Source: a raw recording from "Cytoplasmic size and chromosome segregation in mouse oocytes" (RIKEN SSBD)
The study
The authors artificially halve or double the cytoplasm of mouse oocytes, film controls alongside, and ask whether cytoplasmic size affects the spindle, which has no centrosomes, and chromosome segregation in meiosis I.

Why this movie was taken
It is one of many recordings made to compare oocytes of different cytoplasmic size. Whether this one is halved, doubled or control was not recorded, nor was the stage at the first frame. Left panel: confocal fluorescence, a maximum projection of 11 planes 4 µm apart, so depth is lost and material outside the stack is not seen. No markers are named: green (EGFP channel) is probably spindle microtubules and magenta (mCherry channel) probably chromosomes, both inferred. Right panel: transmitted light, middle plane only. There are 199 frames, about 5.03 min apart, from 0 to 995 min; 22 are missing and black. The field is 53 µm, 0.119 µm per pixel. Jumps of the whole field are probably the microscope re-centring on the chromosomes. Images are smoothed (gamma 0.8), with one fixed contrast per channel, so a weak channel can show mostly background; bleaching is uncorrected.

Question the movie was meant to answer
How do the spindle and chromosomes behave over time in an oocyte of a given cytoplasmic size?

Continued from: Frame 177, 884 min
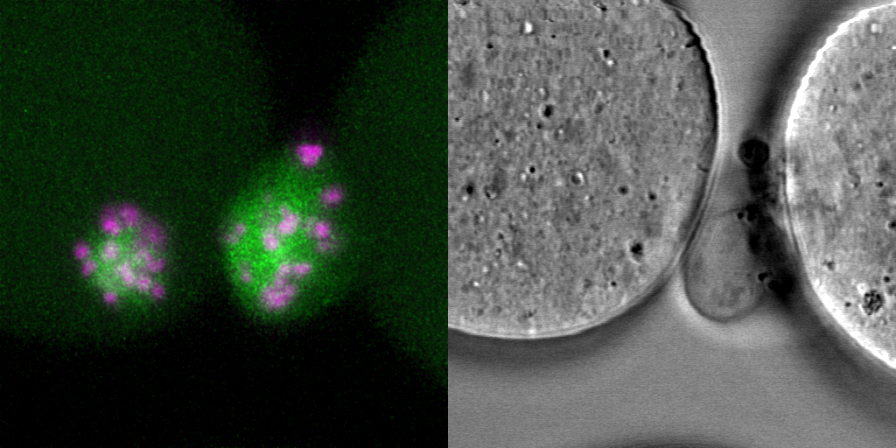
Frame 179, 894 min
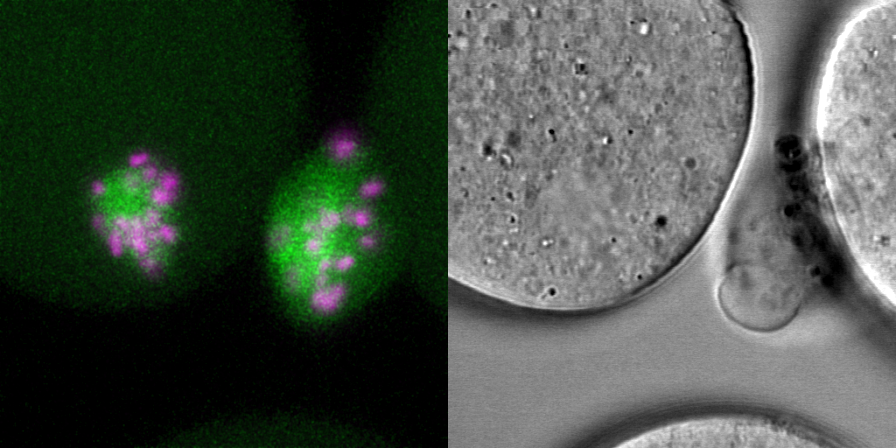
The polar body stays unorganised and M-phase-like, squeezed slightly longer between its neighbours. By 894 min it is about 21 × 15 µm, against 21 × 16 µm at 884 min, with nearly the same projected area. In transmitted light its free end looks like a rounded lobe about 10 µm wide, but the fluorescent outline has no notch or lobe there, so this is probably one focal section near the cell's surface rather than a bulge or bleb. The deepest chromosome cluster lies at that end, but there are still no poles or nucleus.

The isolated chromatin body moves with the dark round structure, now visibly granular, which strengthens the case that it belongs to that material; shed chromatin and autofluorescent debris remain possible.

In the flanking oocyte, the rosette-like spread of dyads at 889 min becomes an arch again by 894 min, leaving microtubules exposed on one side. This repeat fits a wobbling spindle, though dyad movement is not excluded. Neither a stable plate nor anaphase is evident.

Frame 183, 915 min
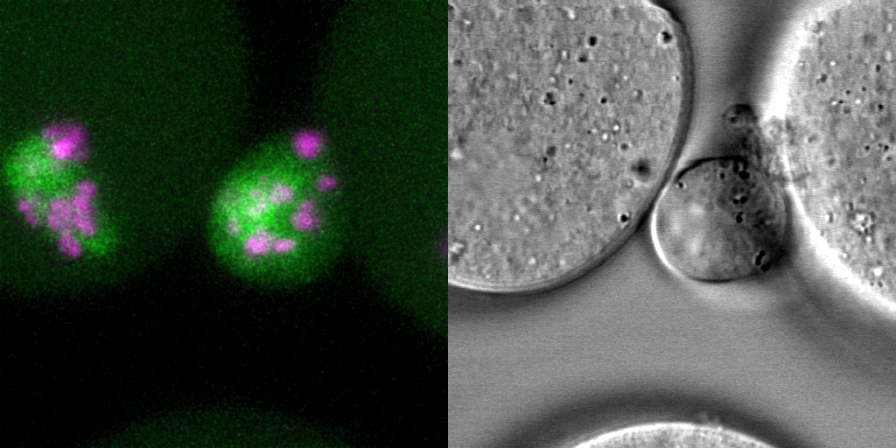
The flanking oocyte's probable meiosis II spindle now shows clearer polarity, but its chromosomes are not all aligned. From 900 min the dyads resolve into a belt with microtubules beyond it on both sides, in a figure about 17 µm long by 915 min. A smaller group stays about 8 µm from the belt, beside the larger microtubule mass. It may lack biorientation, since two very unequal groups do not resemble anaphase; tilt or a distorted spindle could also explain it. The abrupt change at 894–900 min suggests rotation into a side view more than sudden assembly.

The polar body rounds up to about 16 × 18 µm as pressure from its neighbours probably eases, and it remains without poles or a nucleus. Dark droplets now lie within its smooth outline, favouring segregated organelles, although granular material also persists outside. The isolated chromatin body stays with that outer material but now lies about 4 µm from the round structure, weakening my link between them.

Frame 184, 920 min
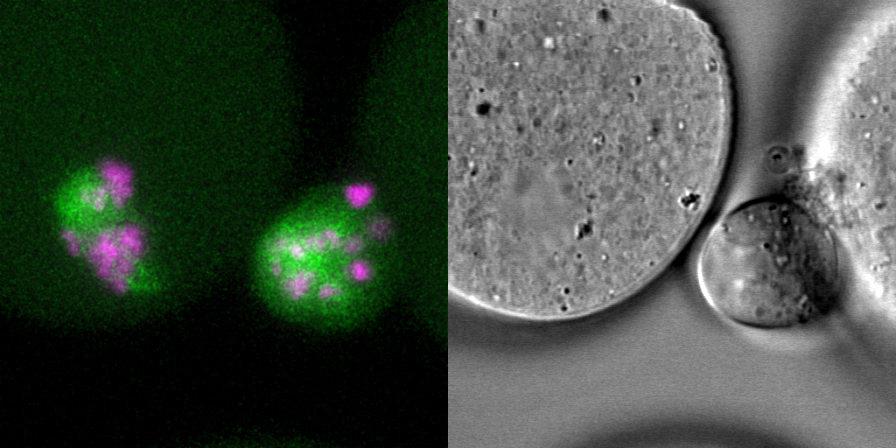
The flanking oocyte still has not aligned all its dyads on its probable meiosis II spindle. The smaller group remains about 8 µm from the belt, beside the larger microtubule mass, and has now stayed apart for several frames. Poor biorientation or a distorted spindle would explain this, though a tilted view is still possible. The two groups remain unequal and do not move apart, so anaphase is not evident. The figure holds its place within the oocyte, and a granule-poor patch beside the dyads coincides with its larger microtubule mass, consistent with a spindle excluding organelles.

The polar body stays round and M-phase-like, without poles or a nucleus, and its scattered chromosomes keep nearly the same arrangement. Brightness differs between bodies, probably because the imaged depth changed. The isolated chromatin body still lies at its margin beside the granular material, while the small round structure is now nearly 6 µm from it, in projection, further weakening the idea that they belong together.

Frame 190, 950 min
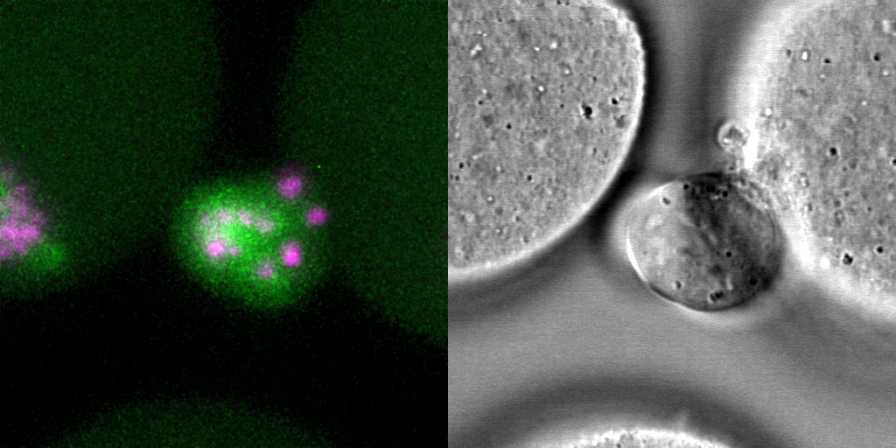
The flanking oocyte still has not gathered its dyads on a plate, and the misalignment now looks more genuine. At 920–925 min the smaller chromosome group was still compact, but from 930 min it opens into separate bodies, and dyads lie over and around most of the microtubule mass. A microtubule tip persists beyond them at one end, so some polarity remains. Unstable kinetochore attachments or poor biorientation could explain this; rotation could change the view, but a well-aligned plate should not look so dispersed. No anaphase is evident before the figure partly leaves the field at 950 min.

The polar body remains M-phase-like, without a nucleus or poles, and its outer chromosomes keep nearly the same spacing. Dark granules stay on the side facing the other oocyte, within a smooth outline, supporting organelle segregation. By 950 min the three outer chromatin bodies fall within or at that outline, so my suggestion that they had been shed now looks less likely, though overlap in depth remains possible. The small round structure lies about 6 µm away, without visible chromatin.

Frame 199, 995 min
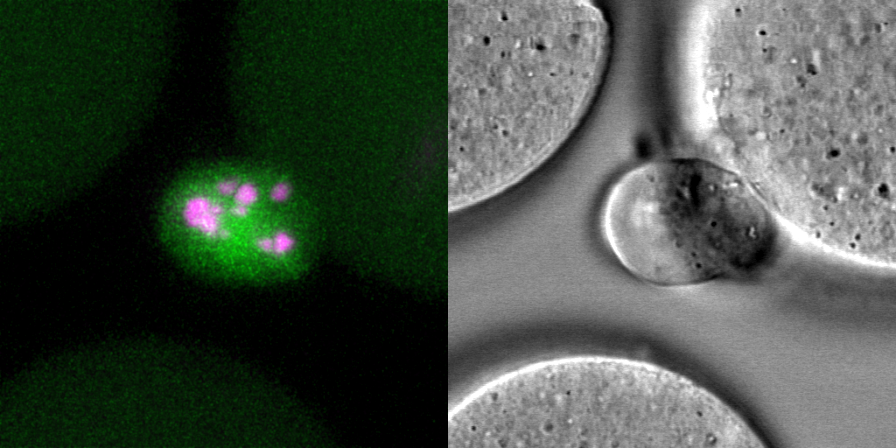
The polar body's chromosomes begin to gather, still without poles or a visible nucleus. At 955 min the bodies in its granule-poor half are mostly separate; by 975 min some touch, and by 980–995 min most of those form one bright clump about 4 µm wide. Chromosomes may be coalescing as the polar body leaves its M-phase-like state or degenerates. However, it is squeezed longer, to about 22 µm at 985 min, and then partly rounds up again, so tilt could stack bodies in projection. Its probable tubulin signal stays bright and diffuse, with no clear change in how evenly it is spread.

The three outer bodies keep roughly their spacing and by 995 min all lie inside the tubulin outline, further weakening my idea that they were shed. Dark granules stay in the half facing the oocyte within a smooth membrane, supporting organelle segregation over lysis.

The flanking oocyte's spindle leaves the field by about 985–995 min, so its final alignment remains unknown. Because tracking changed oocytes near 75–91 min, nuclear breakdown and the later division were recorded in different cells, so the recording cannot time one oocyte's whole meiosis I.

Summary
A mouse oocyte builds its meiotic spindle without centrosomes, then uses an off-centre division to discard one homologue set in a small polar body. Here a first oocyte's germinal vesicle is intact at 0 min and gone by 10 min. Tracking moves at 75–91 min to an adjacent oocyte at a similar stage and stays with it through division. Its probable bivalents surround a microtubule mass by 90–106 min, and a bipolar barrel with a broad chromosome belt forms by 171–231 min. The spindle then rotates and approaches the cortex by 487 min, while one chromosome stays near a pole until 523 min. Anaphase I begins between 553 and 563 min. A chromatin body lags midway at 568 min, and trailing bodies have joined the polar body's set by 603 min. The central spindle narrows to a knot by 623–628 min and is lost by 648 min. The oocyte enters meiosis II without a visible nucleus, forming a new microtubule mass by 678 min. The polar body instead scatters its chromosomes through diffuse probable tubulin, with some clumping by 980–995 min. A neighbouring oocyte, not the sister, shows poorly aligned dyads at 819–950 min.

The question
Largely, for one oocyte. The movie shows chromosomes around a microtubule mass (106 min), bipolarity with incomplete congression (231 min), a chromosome rim seen pole-on (362 min), a band with one chromosome near a pole (478–523 min), an uneven plate (553 min) and two separating sets (563 min). Segregation includes lagging chromatin that reached the polar body's set, but whether the final chromosome count was correct is unresolved. Time from nuclear breakdown is also unknown for this cell, because breakdown was seen only in the first oocyte. Cytoplasmic size is unresolved: both tracked oocytes span about 54–58 µm, which suggests halved oocytes, but treatment was not recorded and one recording offers no size comparison.

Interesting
1. A chromosome stays near a pole until about 30–40 min before anaphase, and chromatin then lags at 568 min. Late or wrong attachments could link these events, but whether the same chromosome is involved is unknown; confidence in the lagging is high, in the link low. Test by tracking labelled kinetochores in three dimensions at shorter intervals, then counting chromosomes in the egg, across oocyte sizes.

2. Sister cells diverge: the oocyte rebuilds a microtubule mass, while its polar body scatters chromosomes from 663 min without poles or a nucleus. The polar body may retain Cdk1 activity but lack pole-organising factors, or be degenerating. The difference is clear, its cause uncertain. Test with a Cdk1 sensor, pericentrin labelling and a viability dye.

3. The polar body is nearly granule-free at 573 min, but by 995 min dark granules fill the half facing an oocyte. Organelles excluded at division may later segregate or cluster; focus and overlap limit confidence to moderate. Test by three-dimensional imaging of mitochondria and lipid droplets, with actin or microtubules disrupted.

4. The neighbouring oocyte, smaller at about 49 µm, has dyads that alternate between arch and rosette, with a separate group at 900–920 min and dispersal by 950 min. Unstable attachments could cause this, as could a wobbling spindle; confidence is low to moderate. Test by tracking kinetochores and poles in three dimensions, with cold-stable microtubule assays, across oocyte sizes.

